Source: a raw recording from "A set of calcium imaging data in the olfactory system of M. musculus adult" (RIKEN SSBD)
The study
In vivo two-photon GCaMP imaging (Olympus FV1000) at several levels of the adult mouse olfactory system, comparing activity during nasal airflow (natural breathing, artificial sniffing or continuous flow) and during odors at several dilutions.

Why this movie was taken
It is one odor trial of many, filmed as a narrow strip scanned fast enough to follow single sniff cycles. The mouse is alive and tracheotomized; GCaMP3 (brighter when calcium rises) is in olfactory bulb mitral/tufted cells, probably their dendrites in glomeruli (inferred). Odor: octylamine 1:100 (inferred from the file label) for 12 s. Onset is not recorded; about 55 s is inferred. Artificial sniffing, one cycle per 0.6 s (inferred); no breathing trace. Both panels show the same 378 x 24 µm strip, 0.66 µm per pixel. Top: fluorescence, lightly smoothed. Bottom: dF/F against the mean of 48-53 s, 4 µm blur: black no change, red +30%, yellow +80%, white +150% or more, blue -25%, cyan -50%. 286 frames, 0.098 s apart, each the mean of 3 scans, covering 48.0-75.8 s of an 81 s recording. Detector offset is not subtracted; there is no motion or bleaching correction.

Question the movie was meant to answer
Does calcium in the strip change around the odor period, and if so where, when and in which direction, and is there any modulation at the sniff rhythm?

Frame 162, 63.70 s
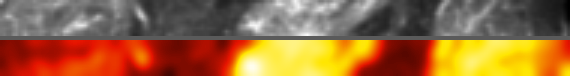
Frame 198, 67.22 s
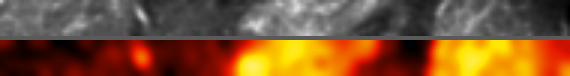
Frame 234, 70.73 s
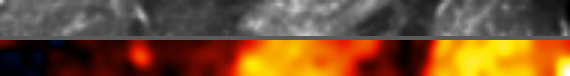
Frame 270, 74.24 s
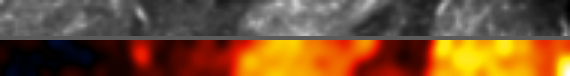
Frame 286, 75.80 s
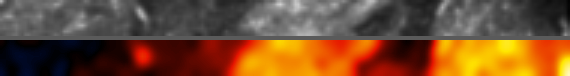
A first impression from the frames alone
One glomerulus loses its sniff pulse but keeps its mean calcium, while its neighbour keeps pulsing. Seen in frames and noted traces: from about 67.5 s the third patch's swing collapses from about 30 points to about 5 within a few sniffs. Peaks fall and troughs rise around a nearly unchanged mean of about +75%. The middle patch still pulses every 0.6 s, so airflow probably continues. Established: indicator decay alone is too quick to hold such a plateau. Inference: the drive switches from phasic to tonic at the same average level in one glomerulus only. Possible causes are octylamine retained in mucus over a near-saturated high-affinity input, self-sustained tuft firing, or loss of the inhibition that sharpened the cycle. The summary's report of the same loss in all four octylamine trials makes chance unlikely.

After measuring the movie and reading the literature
One smell unit stops pulsing yet stays active
When a 12-second octylamine puff should end, one odor-processing unit in a mouse's olfactory bulb stopped pulsing with each artificial sniff while its average calcium fell only 5-12% over the next few seconds, and a neighbour kept a weakening pulse; this was seen in 4 of 4 trials of one field, and its cause is untested.

The cause cannot be tested here: there is no valve, PID or airflow record, no sensory-axon movie of this field, and no other odor. What follows is one field in four trials.

During octylamine two strongly responding patches, probably glomeruli, pulse with each artificial sniff. When the 12 s odor should have ended they part ways. The third patch stops pulsing but stays active; the middle one keeps a fading pulse.

The observation is sound in 4 of 4 trials. The third patch's swing falls from 45-49% of resting fluorescence to 1.6-3.5% (this movie 48.5 to 3.5), while its mean falls 5-12%. By 72-75 s the mean is down 10-22%, so "unchanged" is approximate and brief. The middle patch keeps 40-56% of its swing and its mean falls 18-23%. Half the third patch's swing is gone 12.2-13.1 s after onset, also in the trial that starts late; the middle patch follows 2.3-3.5 s later.

Frames are not repeated or clipped, focus holds, sniff-locked motion is tiny and no large opposing pulses hide inside the patch. Averaging keeps 96% of the swing, free frequency does not restore it, and sub-regions agree. Projection is not involved, and the excerpt hides only the last 5 s. Calcium signals fall within a sniff with an apparent time constant of 0.6-0.7 s at most, so the indicator cannot hold a plateau fading over 23-39 s.

Before odor, clean-air sniffing gives a 6-10% pulse here. At 69.2-72.2 s the swing is smaller than that in 4 of 4 trials, and an injected clean-air pulse is recovered, though narrowly in trial 5. Against lasting occlusion, a rhythm of clean-air size but altered phase is present at 72-75 s in trials 2 and 4.

I infer that octylamine retained in the nose sustains receptor drive and temporarily masks sniff input, the neighbour's receptors being less occupied (about 45%). Persistent firing within the bulb is the main rival. A pump or airflow change remains possible, because every patch loses swing and the middle pulse shrinks and advances by 59-73 degrees. "Switch of drive" is inference; the switch in signal is seen.

The record has no paper; the probable source, Iwata et al. 2017, was unavailable, and its Figures 5 and S5 may contain these traces. The nearest paper opened, PMC8059884, reports tonic and sniff-coupled glomeruli and slow offsets. Tonic plus phasic components and post-odor persistence are known. What is left is the switch at odor end in one glomerulus beside a pulsing neighbour: a reproducible new case of a known kind.

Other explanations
(a) Self-sustained mitral/tufted activity after odor (persistent discharge or afterimage), about 25%. For: slow glomerulus-specific plateau, largely without sniff rhythm. Against: does not by itself explain the transient loss of the clean-air pulse. Untested without axon imaging.
(b) Loss of cycle-locked inhibition that carved the troughs, or a mix with (a), about 14%. For: troughs rise as peaks fall; a sniff rhythm of altered phase in T at 72-75 s in trials 2 and 4 (6.6% and 9.2%; off-frequency maximum 4.1 and 5.9) could be sniff-linked inhibition. Against: absent in trials 1 and 5; removing inhibition alone would not lower the peaks (inference).
(c) Sniff pump or airflow changed at odor end, about 11%. For: all patches lose swing; M's pulse shrinks, fits best at 1.70 instead of 1.67 Hz, and its phase is 59-73 degrees earlier by 72-75 s than at 64-67 s, in 4 of 4. Against: M keeps 40-56% while T keeps 3-7%, and a free frequency does not restore T's pulse. A region-specific airflow change is not excluded.
(d) Focus, motion, saturation, phase cancellation, averaging or indicator decay, below 5%: checks argue against.

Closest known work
Nearest opened: PMC8059884 (by search words): glutamate input to mitral/tufted cells. Some glomerulus-odor pairs show tonic signals without respiratory modulation while other glomeruli responding to the same odor are coupled, and some "prolonged increases ... returned slowly to baseline after odorant offset". Same: tonic versus sniff-coupled glomeruli, slow offset. Left as new: one glomerulus going from strongly sniff-coupled to nearly unmodulated at about odor end, with its mean falling only 5-12%, beside a neighbour that still pulses.
PMC3398873 (opened by search words): rat voltage-dye signals have a tonic component plus a sniff-locked phasic one under imposed sniffing. Differs: the tonic part is described as lasting for the odor; no post-odor dissociation in the passages read.
PMC13066794 (opened by search words): odor-specific OFF activity persists long after odor in mouse bulb. Differs: OFF ensembles are nearly exclusive of ON; no sniff pulses in the passages read.
PMC6768483 (opened by search words): airflow-driven sensory input in ventral lateral bulb, and a suggestion that odor transduction inhibits the mechanosensory response. Same: odor occluding airflow response. Differs: sensory neurons, not after odor.
PMC7378796 (opened by search words): sniff-locking of sensory and mitral/tufted signals; no post-odor case in the passages read.
Matsumoto et al. 2009 (persistent discharge of mitral cells) and Patterson et al. 2013 (PMC3761593, odor afterimage): seen as citations; PMC3761593 is not in the open collection, so neither was read. Their titles make post-odor persistence known.

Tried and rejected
Repeated frames, saturation; lateral motion at sniff rate; focus change by template correlation; phase cancellation inside T by pixel-wise demodulation (local amplitudes in trials 2 and 4 are slightly above noise, 0.057 and 0.058 against 0.042 and 0.035); indicator decay. Added on re-check: injected pulse, free frequency, sub-ROIs, averaging loss. Narrowed on re-check: "nearly the same average for about eight seconds" was too strong (10-22% lower by 72-75 s), M's phase advance is 59-73 degrees, and clean-air occlusion holds in 4 of 4 only at 69.2-72.2 s. Literature: all ten searches used; no report of the same dissociation was found.

